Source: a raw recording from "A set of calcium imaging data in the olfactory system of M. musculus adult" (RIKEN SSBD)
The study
In vivo two-photon GCaMP imaging at several levels of the adult mouse olfactory system, comparing activity during different kinds of nasal airflow and during odors at several dilutions.

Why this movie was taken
It is one trial of a guaiacol/acetophenone series under continuous or periodic airflow. Here the label indicates acetophenone 1:100 with continuous airflow instead of sniff pulses; the odor itself may be pulsed. The signal is thought to come from mitral/tufted cell dendrites in glomeruli (inferred; GCaMP variant not recorded). Both panels show the same 509 x 24 µm strip, 0.66 µm per pixel. Top, gray: fluorescence, fixed contrast, lightly smoothed. Bottom: dF/F against the mean of 47-52 s, 4 µm blur: black no change, red +30%, yellow +80%, white +150% or more, blue -25%, cyan -50%. 207 frames, 0.106 s apart, each the mean of 3 scans, cover 47.0-68.8 s of a 76 s recording. Odor timing is not recorded; onset near 54 s is only inferred from sampled trials of the series. Motion and bleaching are uncorrected and detector offset is not subtracted, so small or slow changes need caution. The trial was not chosen for its content and may be uneventful.

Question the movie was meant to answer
Does fluorescence along the strip change around odor delivery under continuous airflow, and if so where, when and in which direction?

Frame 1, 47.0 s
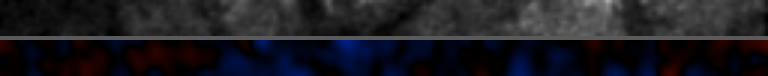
The strip probably crosses several glomeruli of the olfactory bulb, where axons of sensory neurons sharing one odorant receptor excite the apical dendritic tufts of mitral and tufted cells. GCaMP in those dendrites brightens as calcium enters during synaptic drive and spiking, and dims when ongoing activity is suppressed. Periglomerular and short-axon cells, known from other work, inhibit both the sensory terminals and the tufts, so an odor can excite some glomeruli and silence others. Nasal airflow matters because sensory neurons also respond to mechanical pressure, and sniff pulses normally package input into bursts. Continuous flow removes that pacing, so this trial asks how acetophenone alone drives or suppresses each glomerulus.

At this point the tissue appears to be at rest. Resting GCaMP fluorescence is uneven, with one bright patch about 60 µm wide flanked by darker gaps, consistent with a dendrite-rich glomerulus bordered by unlabelled cells or vessels, though expression level and depth could also set brightness. The dF/F departures are weak, patchy and of both signs, including a slight dip along part of the strip, and no glomerulus-sized domain stands out. Because this frame falls inside the baseline window, I read these as ordinary fluctuation plus noise, not odor responses.

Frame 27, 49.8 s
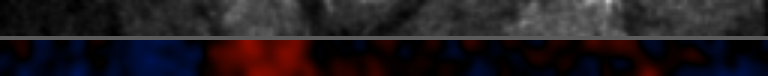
One glomerulus appears to become spontaneously active, well before the inferred odor onset. Dendritic tufts filling a moderately bright patch about 50-60 µm wide, not the brightest one noted earlier, dip by about 12% at 48.2 s, return to baseline, rise briefly by about 10% at 49.3 s, relax, and rise again to 12-13% at 49.8 s. The second rise covers the whole patch and ends near the dark gap beside it, while the neighbours do not follow, which argues against sideways tissue movement or a global brightness change.

In other work, mitral and tufted cells of one glomerulus fire together through electrical coupling and shared glutamate, often led by bursting external tufted cells. Such bursts, or airflow-driven sensory input, probably explain these rises. Its neighbour across the gap brightens by a similar amount at 48.6 s and a domain near the far end more weakly at 48.8 s, both fading before 49.3 s, so tentatively, glomeruli fluctuate independently. Some baseline variation is therefore organised by glomerulus, and a later odor response must exceed it.

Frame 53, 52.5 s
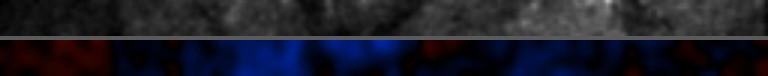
The glomerulus that brightened at 49.8 s is fluctuating rather than holding an active state. Its tufts reach about 16% above baseline at 49.9 s, drop to about 15% below by 50.5-50.6 s, jump to nearly 20% above at 50.8 s, slip slightly below baseline at 51.7 s, recover weakly, then lie about 10% below baseline at 52.5 s. Brief bursts of shared tuft activity separated by quieter periods could produce this, with calcium clearing between them. The baseline average includes the bursts, so the dips may simply be tufts pausing; they need not mean added inhibition.

The neighbour across the dark gap brightens by about 7% around 50.7-50.8 s, starting just before this glomerulus bursts, and dims with it at 52.5 s. That shared timing weakens my earlier suggestion of independent fluctuation: shared input or local inhibition could link them, as could a slight focus shift. The swings keep no steady rhythm, so neither the continuous airflow nor breathing obviously paces them. All this precedes the inferred odor onset, so I do not read the dips as acetophenone suppression; a real response would need to be larger or outlast these swings.

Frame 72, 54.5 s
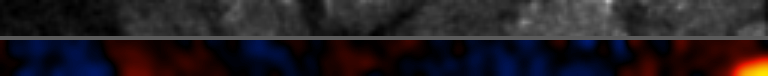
Acetophenone may now be driving its first strong response. Between 54.4 and 54.5 s, a small compartment at the far end of the strip, beyond the brightest glomerulus, goes from about baseline to roughly 80% above it at its core, several times larger than the earlier swings. Its fluorescence also rises visibly, while landmarks elsewhere stay in place, so sideways tissue movement is unlikely. Such a fast rise fits calcium entering as sensory axons release glutamate onto the tufts, with the timing close to the inferred odor onset. The strip cuts through the active patch, about 25 µm across, so it could be the rim of a glomerulus or a single tufted or periglomerular cell body. With only one frame at this level, a spontaneous burst remains possible.

The fluctuating glomerulus bursts by only about 13% at 53.1 s, returns to baseline by 53.6 s and partly rises at 54.2 s. Its neighbour peaks separately at 52.9 s, at about 12%, which again favours partly independent activity. Neither has joined the strong response.

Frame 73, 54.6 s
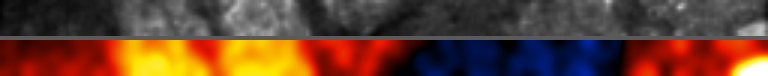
Acetophenone now appears to be recruiting several glomeruli almost together. Within one 0.1 s frame, the tufts in two adjacent patches, each about 60 µm wide and in the opposite half of the strip, jump from near baseline to roughly 70-90% above it. The far-end compartment, which led by about a frame, climbs to 150% or more. That makes the isolated spontaneous burst I left open at 54.5 s less likely; shared sensory drive fits better. The small lead could reflect receptors with higher affinity for the odor.

Weaker rises of about 20-40% flank the active patches, either from modest activation or from scattered, out-of-focus light. The brightest glomerulus does not join in. Its lack of response, with landmarks elsewhere staying put, argues against a global brightening or tissue shift. It sits slightly below baseline, but much as it did a frame earlier, so this is not yet evidence of lateral inhibition; its receptor may simply bind acetophenone poorly.

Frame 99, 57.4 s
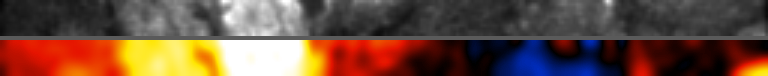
Acetophenone input now arrives as a train of volleys about 0.6 s apart. Tufts in the weaker of the paired glomeruli peak near 145% above baseline at 54.8 s and again at 55.5, 56.1, 56.8 and 57.3 s, emptying to 25-35% in between, while the strongest stays above 100%. The near-end domain follows with peaks that shrink from about 115% to 45%, which suggests adapting input or growing inhibition. No such rhythm preceded the response, so pulsed odor delivery probably paces it; residual breathing should have been present before.

The domains differ in how they follow. The one before the far end peaks near 55% at 55.0 s, falls to about 10% by 55.6 s and barely answers later volleys, fitting fast-adapting input or early feedback inhibition. The strongest glomerulus's other neighbor first exceeds 80%, then answers every volley by about 55%, peaking some 0.2 s after the weaker partner, so its drive comes late in each cycle.

The brightest resting glomerulus dips with the first volley, to about -15% overall at 55.4 s, then eases late in each cycle. Lateral inhibition could cause this, but so could a loss of ongoing sensory glutamate, which usually accompanies tuft suppression in other work [PMC8059884]; a focus shift could add to it.

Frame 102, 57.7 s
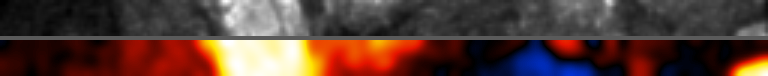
The volley of 57.3 s drains out of the glomeruli at different times, so they pass through the same cycle out of step. Tufts in the weaker partner fall from about 95% above baseline to 20% in 0.3 s, and the domain at the near end drops with them from about 30% to 5%. Such a steep decay suggests calcium entry there largely stops while the indicator empties, probably because odor drive lapses between pulses, though periglomerular inhibition could help cut it short.

The far-end compartment reaches its low first, at 57.5 s, and has largely recovered by 57.7 s. The strongest glomerulus only dips, from above 150% to about 108% at 57.6 s, then climbs toward 140%. Both are therefore already receiving the next volley while the weaker partner is still empty. The domain beside the strongest glomerulus runs later still, peaking near 55% at 57.6 s, as it did late in each earlier cycle.

The brightest resting glomerulus eases to about baseline at that moment and then starts to dip again as the strongest one refills. That opposition fits recurring inhibition, though focus movement could contribute; a single rigid shift would not readily produce staggered timing across the active sites.

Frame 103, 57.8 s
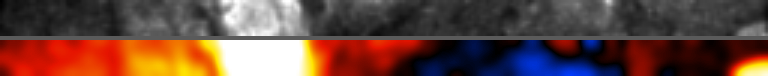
The next volley reaches the weaker partner and the near-end domain, about 0.1 s after it began refilling the strongest glomerulus and the far-end compartment. In one 0.1 s frame, the partner's tufts climb from about 20% to 55-60% above baseline and the near-end domain from about 5% to 30%, while the strongest glomerulus again exceeds 150%. A shared volley of sensory input could reload calcium this fast, perhaps amplified by bursting external tufted cells. The upswing falls about 0.6 s after the previous one, keeping the beat set since the response began, so odor pulsing remains the likelier pacemaker than breathing.

On the strongest glomerulus's other side, the neighboring domain falls from about 35% to 20%, because its own activity peaked late in the previous cycle. The brightest resting glomerulus slips from about baseline to 7% below, with a stronger local dip that spreads toward that neighbor. Recurrent lateral inhibition would fit this timing, but tissue pulsing in depth could too; stable landmarks exclude only large sideways movement.

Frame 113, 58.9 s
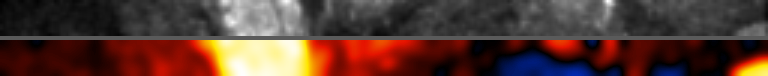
The responding glomeruli keep repeating one cycle, with different domains peaking in a fixed sequence. Tufts in the weaker partner peak near 110% at 57.9 s, fall to about 20% by 58.3 s, return to nearly 100% at 58.5 s and collapse to roughly 20% by 58.9 s; the near-end domain follows in smaller swings. The cycle lasts about 0.6 s, the interval used for artificial sniffs in this series' periodic-airflow trials. Since this trial showed no such rhythm before the response, pulsed odor probably paces it, rather than residual breathing.

The far-end compartment and the strongest glomerulus dip at 58.1 s and recover by 58.3 s, while the partner is still low. A rigid focus shift does not easily explain that lag, which fits glomerulus-specific input timing. The other neighbor peaks last, at 58.1 and 58.8 s, near 35-45%.

The brightest resting glomerulus rises about 10% above baseline at 58.1 and 58.7 s and sinks slightly below it between. The swing is spread across the whole glomerulus while its landmarks stay put, which fits rhythmic inhibition lifting late in each cycle. Depth movement locked to the pulses is not excluded, so inhibition remains tentative.

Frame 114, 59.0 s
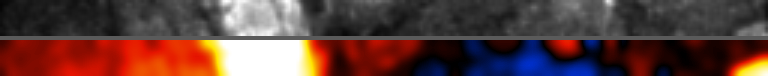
Another cycle begins on schedule: tufts in the weaker partner reload from about 18% to 37% above baseline within one 0.1 s frame, and the near-end domain from about 6% to 20%. The strongest glomerulus rises with them, back above 150%, having already begun to recover a frame earlier. Upswings near 57.8, 58.4 and now 59.0 s keep the interval at about 0.6 s, so shared, probably pulsed odor input could be recharging these tufts with calcium.

The dim gap between the partner and the near-end domain brightens as well, so some of the rise there may be out-of-focus or scattered light rather than local tuft activity.

Beyond the strongest glomerulus, the neighboring domain falls from about 25% to 15% as its late-phase response ends, and the brightest resting glomerulus slips just below baseline, with a local dip that widens toward that neighbor, as at 57.8 s. Recurrent lateral inhibition fits this opposition, but focus movement locked to the pulses would repeat just as faithfully, so recurrence alone cannot separate them.

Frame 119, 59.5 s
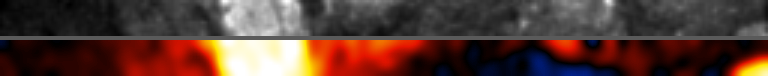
The responding glomeruli complete another cycle, again out of step. Tufts in the weaker partner peak near 105% above baseline at 59.1 s, then lose most of that signal, reaching about 20% by 59.5 s; the near-end domain peaks at about 35% but is almost back at baseline by 59.4 s. Calcium entry there probably lapses between volleys while the indicator empties.

The far-end compartment leads: it starts falling from about 59.0 s, is lowest at 59.3 s and has already rebounded by 59.5 s. The strongest glomerulus stays above 100%, dipping at 59.3-59.4 s before recovering. Its neighbor on the other side peaks near 50% at 59.3 s, about 0.2 s after the weaker partner, and then fades. It has kept that lag in every cycle, so I read it as an odor response arriving late in the cycle, through slower sensory input or tufts released from early inhibition.

During the neighbor's peak, the brightest resting glomerulus rises about 12% above baseline and small bright structures stand out, before it sinks back. Those structures brighten in place, which fits local tuft or cell activity, but the optical plane could also shift slightly in depth, so inhibition there remains possible rather than shown.

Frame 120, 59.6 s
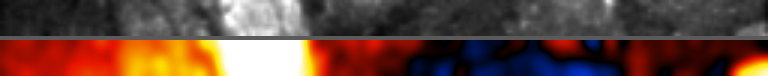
Another volley recharges the paired glomeruli, about 0.6 s after the upswing near 59.0 s. Within one 0.1 s frame, tufts in the weaker partner climb from about 20% to 60% above baseline, and the strongest glomerulus exceeds 150% across nearly its full width. Calcium entry driven by shared, probably pulsed odor input fits this rapid reload. The far-end compartment stays roughly steady because it refilled a frame earlier, so the sites follow the same beat at different phases.

The near-end domain rises from about 4% to 25%, but the dim gap beside it rises almost as much, with no clear border between them. Light scattered from the active pair, or diffuse neuropil activity, could contribute there, so I am less confident that the near end is a separately responding glomerulus.

Beyond the strongest glomerulus, the neighbor falls from about 30% to 17% as its late response fades, and a weak dip widens across the tissue beyond it, again on the upswing. Recurrent inhibition or a pulse-locked tilt of the tissue could explain this dip.

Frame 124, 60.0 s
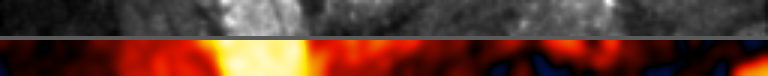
Calcium drains from the responding glomeruli between volleys, at different speeds. Tufts in the weaker partner peak near 105% above baseline at 59.7 s, then fall to about 27% by 60.0 s, while the near-end domain drops from about 35% to near baseline. The strongest glomerulus slips from above 150% only to about 110%, then begins to recover, probably because it receives more sustained excitation, although the true height of its peaks is hidden. The far-end compartment falls to about 15% at 59.9 s and begins to recover before the partner does, keeping its lead.

The strongest glomerulus's other neighbor rises from about 15% to 40% by 59.9 s, again 0.2 s after the partner's peak. A delay repeated in every cycle since the first volley makes it a phase-shifted odor response, with slower sensory input or release from early inhibition as possible causes.

The brightest resting glomerulus also rises, to about 17% above baseline, and its late-cycle peaks have grown steadily since the response began. Waning inhibition or a slow change in depth could produce that drift, and the movie does not separate them.

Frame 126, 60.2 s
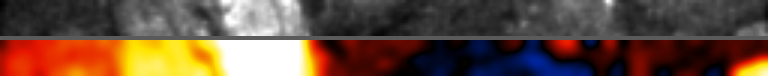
The next volley reaches the responding glomeruli in sequence. At 60.1 s, tufts in the strongest glomerulus climb from about 125% to about 150% and the far-end compartment also strengthens, while the weaker partner stays near 20%. One frame later, the partner jumps to about 85% and the near-end domain from about 7% to 35%. The same lead appeared near 57.7 and 58.3 s, so it is a stable feature of the cycle. In other work, onset latencies of glutamate input differ between glomeruli and repeat across inhalations [PMC8059884], which fits. Strength alone does not set the order, because the far-end compartment leads slightly although it brightens less than the strongest glomerulus.

The strongest glomerulus's other neighbor fades, and the brightest resting glomerulus loses its rise of about 15% and returns to baseline, with a local dip along one side. Focus movement or lateral inhibition could cause that fall, but a single rigid shift would not readily produce the partner's later jump, which favors real calcium entry. The near-end rise extends some 75 µm without fading much, so scatter alone seems less likely, though its low resting fluorescence inflates dF/F.

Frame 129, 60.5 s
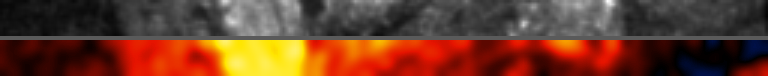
The responding glomeruli empty more nearly together this time, as the volley gives way to another lull about 0.6 s after the last. Tufts in the weaker partner fall from about 95% above baseline at 60.4 s to 33% by 60.5 s, and the strongest glomerulus from above 150% to roughly 90%, its lowest trough since the response began. The near-end domain drops to about 7%, and the far-end compartment fades to 10-15%. A shared pause in sensory drive, with calcium cleared from the tufts, would explain this.

As they fall, the strongest glomerulus's other neighbor climbs from about 10% to 40%, its usual late-cycle response. The region beyond it and the brightest resting glomerulus rise with it, to about 20-25% above baseline, more than in any earlier cycle. Release from inhibition as the strong glomeruli quieten could contribute. Bright points sharpen there while a new dip appears farther along, so a small depth shift may add to the rise.

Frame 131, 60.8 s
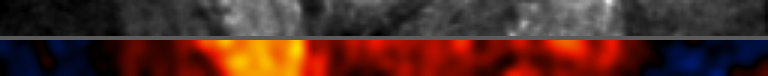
The odor-driven excitation appears to be running down: the volley due near 60.7 s, about 0.6 s after the last, has not reached the two sites that usually lead. Tufts in the strongest glomerulus fall from about 90% to 60% above baseline, mostly in the first 0.1 s, its lowest level since the response took hold, and the far-end compartment loses its signal. The weaker partner, whose upswing is only just due, drops from about 33% to 10%, and the near-end domain slips just below baseline. With no fresh calcium entry, clearance would empty them together. Acetophenone pulses may have ended, or one may be weak; a single missed beat cannot decide.

The strongest glomerulus's other neighbor also fades, from about 40% to 16%, yet the brightest resting glomerulus stays about 20-25% up with the same sharp bright points. In earlier cycles it sank again as that neighbor faded and the strongest refilled. With no refill this time, relief from inhibition could sustain it, but so could the tissue settling at a different depth.

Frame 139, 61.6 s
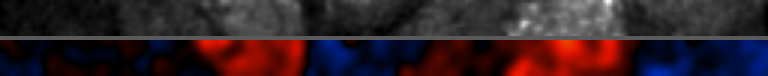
The volley rhythm has stopped: a second beat, due near 61.3 s, also fails to arrive, which makes the end of odor drive likelier than one weak pulse. The tufts do not simply drain together, as I implied at 60.8 s. The weaker partner drifts from about 10% to baseline by 61.2-61.3 s, but the strongest glomerulus holds near 60% until 61.2 s, then drops to about 25% at 61.5 s and 17% at 61.6 s. Such a plateau needs continuing calcium entry, probably from lingering receptor input or self-sustaining tufted-cell activity, which then ceases. Landmarks barely shift, so movement does not readily explain the drop.

The strongest glomerulus's other neighbor falls to about 5% below baseline, with slightly deeper patches, too small to call post-odor inhibition. The brightest resting glomerulus eases to about 10% up at 61.0 s and then varies between 10 and 20% without mirroring the strongest one's fall. That weakens the idea that relief from that glomerulus's inhibition alone keeps it raised; a slow change in its own input or in tissue depth could.

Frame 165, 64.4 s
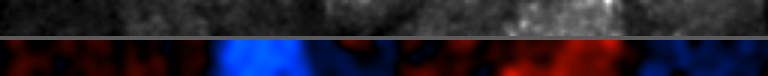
The strongest glomerulus passes from excitation into a deep, sustained suppression. Its tufts fall from about 17% above baseline at 61.6 s to 7% below by 62.0 s and 20% below by 62.6 s, then settle near -25% from about 63.3 s through 64.4 s. The dip fills the whole glomerulus and stops sharply at its edges, while landmarks hold still and the weaker partner stays within about 6-8% of baseline. Movement or bleaching alone therefore cannot easily explain it.

Clearing odor-evoked calcium should only restore the resting level, so ongoing activity has probably been shut off too. Silenced sensory neurons after strong drive, afterhyperpolarization of the tufts or lingering periglomerular inhibition could each do this. This is the glomerulus that burst before odor, so the baseline includes those bursts. Yet the signal now lies below even the deepest brief pauses between them, about -16%, and stays there, so the bursts cannot account for most of the drop.

The brightest resting glomerulus eases to about +5% at 62.6 s, then regains 10-18%, without mirroring the suppression. The near-end domain's rise of about 10% at 63.0 s is too small to interpret.

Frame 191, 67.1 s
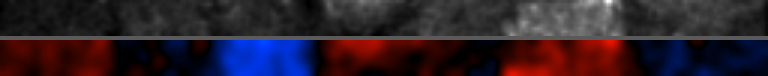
Silencing of the strongest glomerulus persists but begins to ease. Its tufts stay near 25% below baseline through 65.4 s, then lift to roughly 20% below between 66.2 and 67.1 s. The dip still fills the glomerulus to its edges beside a near-baseline partner, so it remains a local suppression, now about five seconds long. No burst like those before odor is visible. Brief synaptic inhibition would probably have faded by now, which favors slowly recovering sensory neurons, prolonged presynaptic inhibition of their axons, or a slow hyperpolarization of the tufts. The partial recovery is small enough that focus drift could contribute.

The near-end domain sits about 5-10% up, with a brief rise to 20% near 66.5 s, and stops at a distinct border with the partner. With the pair inactive, scattered response light cannot explain this, which modestly restores the near end as a separate domain, though its low resting signal inflates the change.

The strongest glomerulus's other neighbor swings between about -9% and +10% without a trend, so its latest rise is not a response. The brightest resting glomerulus stays roughly 5-20% up.

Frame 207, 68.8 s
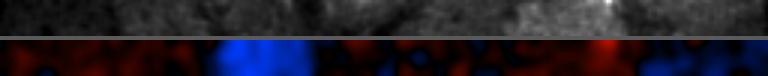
The strongest glomerulus remains suppressed at the end of the recording shown, though the easing seen at 67.1 s persists. Its tufts stay about 20% below baseline, a recovery of only a fifth or so from the deepest level of about -26%. The suppression has now lasted nearly seven seconds, and neither an odor-like volley nor a burst like those before odor breaks it. That persistence fits slowly recovering sensory neurons or long-lasting inhibition of their terminals or of the tufts.

The near-end domain and the brightest resting glomerulus rise and fall roughly together, higher at 67.7 and 68.3 s and lower at 67.5 s, before both fade to about 5% at 68.8 s. These shared swings are small, so residual tissue movement or common input could produce them, and I would not call the near end's brief 17% peak a response.

The trial therefore shows glomerulus-specific excitation, then selective suppression in the most strongly excited glomerulus; acetophenone is the likely cause, though its timing remains inferred.

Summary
Sensory axons sharing a receptor converge on glomeruli and excite mitral and tufted dendrites, while local interneurons restrain both. GCaMP in the presumed mitral/tufted tufts reports the resulting calcium. From 47 to 54 s one glomerulus fluctuated by 10-20% without a steady rhythm, partly shared with its neighbor. At 54.5 s a small far-end compartment rose sharply, and one frame later two adjacent glomeruli followed, the stronger exceeding 150%. About ten volleys then recurred every 0.6 s until 60.4 s. The far-end compartment led, then came the strongest glomerulus, then the weaker partner and near-end domain. The strongest glomerulus's other neighbor answered each volley about 0.2 s later still. Only the domain before the far end was truly brief, fading to about 10% by 55.6 s. After 60.8 s the volleys stopped. The partner returned to baseline, but the strongest held near 60% until 61.2 s, then fell to about 25% below baseline, easing only to 20% below by 68.8 s. Pulsed sensory drive probably produced the excitation; silenced input or lasting inhibition could explain the suppression.

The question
The movie answers this largely. Fluorescence clearly changes, and the change is local: five sites brighten from 54.5-54.7 s and follow a 0.6 s rhythm to about 60.8 s, while a sixth responds mainly at onset. The strongest, which burst spontaneously before odor, then dims selectively from 62.0 s and is still dim at 68.8 s. The brightest resting glomerulus dips by up to 15% from the first volley and recovers gradually. Focus movement is not excluded, but the dip recurs in a repeat trial. In a periodic-airflow trial of this series, the same glomerulus's airflow-locked swings of nearly 20% shrink to about 5% during acetophenone, so real suppression is probable. Those trials show the 0.6 s rhythm before odor, whereas this one shows it only during the response; continuous flow therefore removes resting pacing, and odor pulses probably restore it. Odor timing remains inferred, and no blank trial was available.

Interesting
1. The most strongly excited glomerulus becomes suppressed for nearly seven seconds, below even its pauses before odor. It also falls below baseline after guaiacol in other trials, so the suppression is not special to acetophenone. Sensory-neuron silencing, presynaptic inhibition or tuft hyperpolarization could cause it. I am confident of the drop, not of its cause. Imaging sensory axons alongside tufts, with GABA-B receptors blocked, would help separate these.

2. Glomeruli take fixed places within each 0.6 s cycle, spread over nearly 0.4 s. Other work finds glomerulus-specific latencies in the glutamate input itself [PMC8059884], so late responses need not come from inhibition. I am confident of the order, which repeats in another continuous-airflow trial; the differences between the leading sites shrink to 0.05 s or less with periodic airflow. Recording odor valves with glutamate and calcium sensors together would test its origin.

3. The strongest glomerulus holds a plateau after volleys stop, then falls abruptly while its partner is quiet. With periodic airflow, its after-activity instead comes in separate bumps, which favors lingering, airflow-carried receptor input over self-sustaining tufted-cell activity. I am confident of the plateau here, less of its cause; a repeat trial declined more gradually. Silencing sensory axons optogenetically during the plateau would distinguish these.

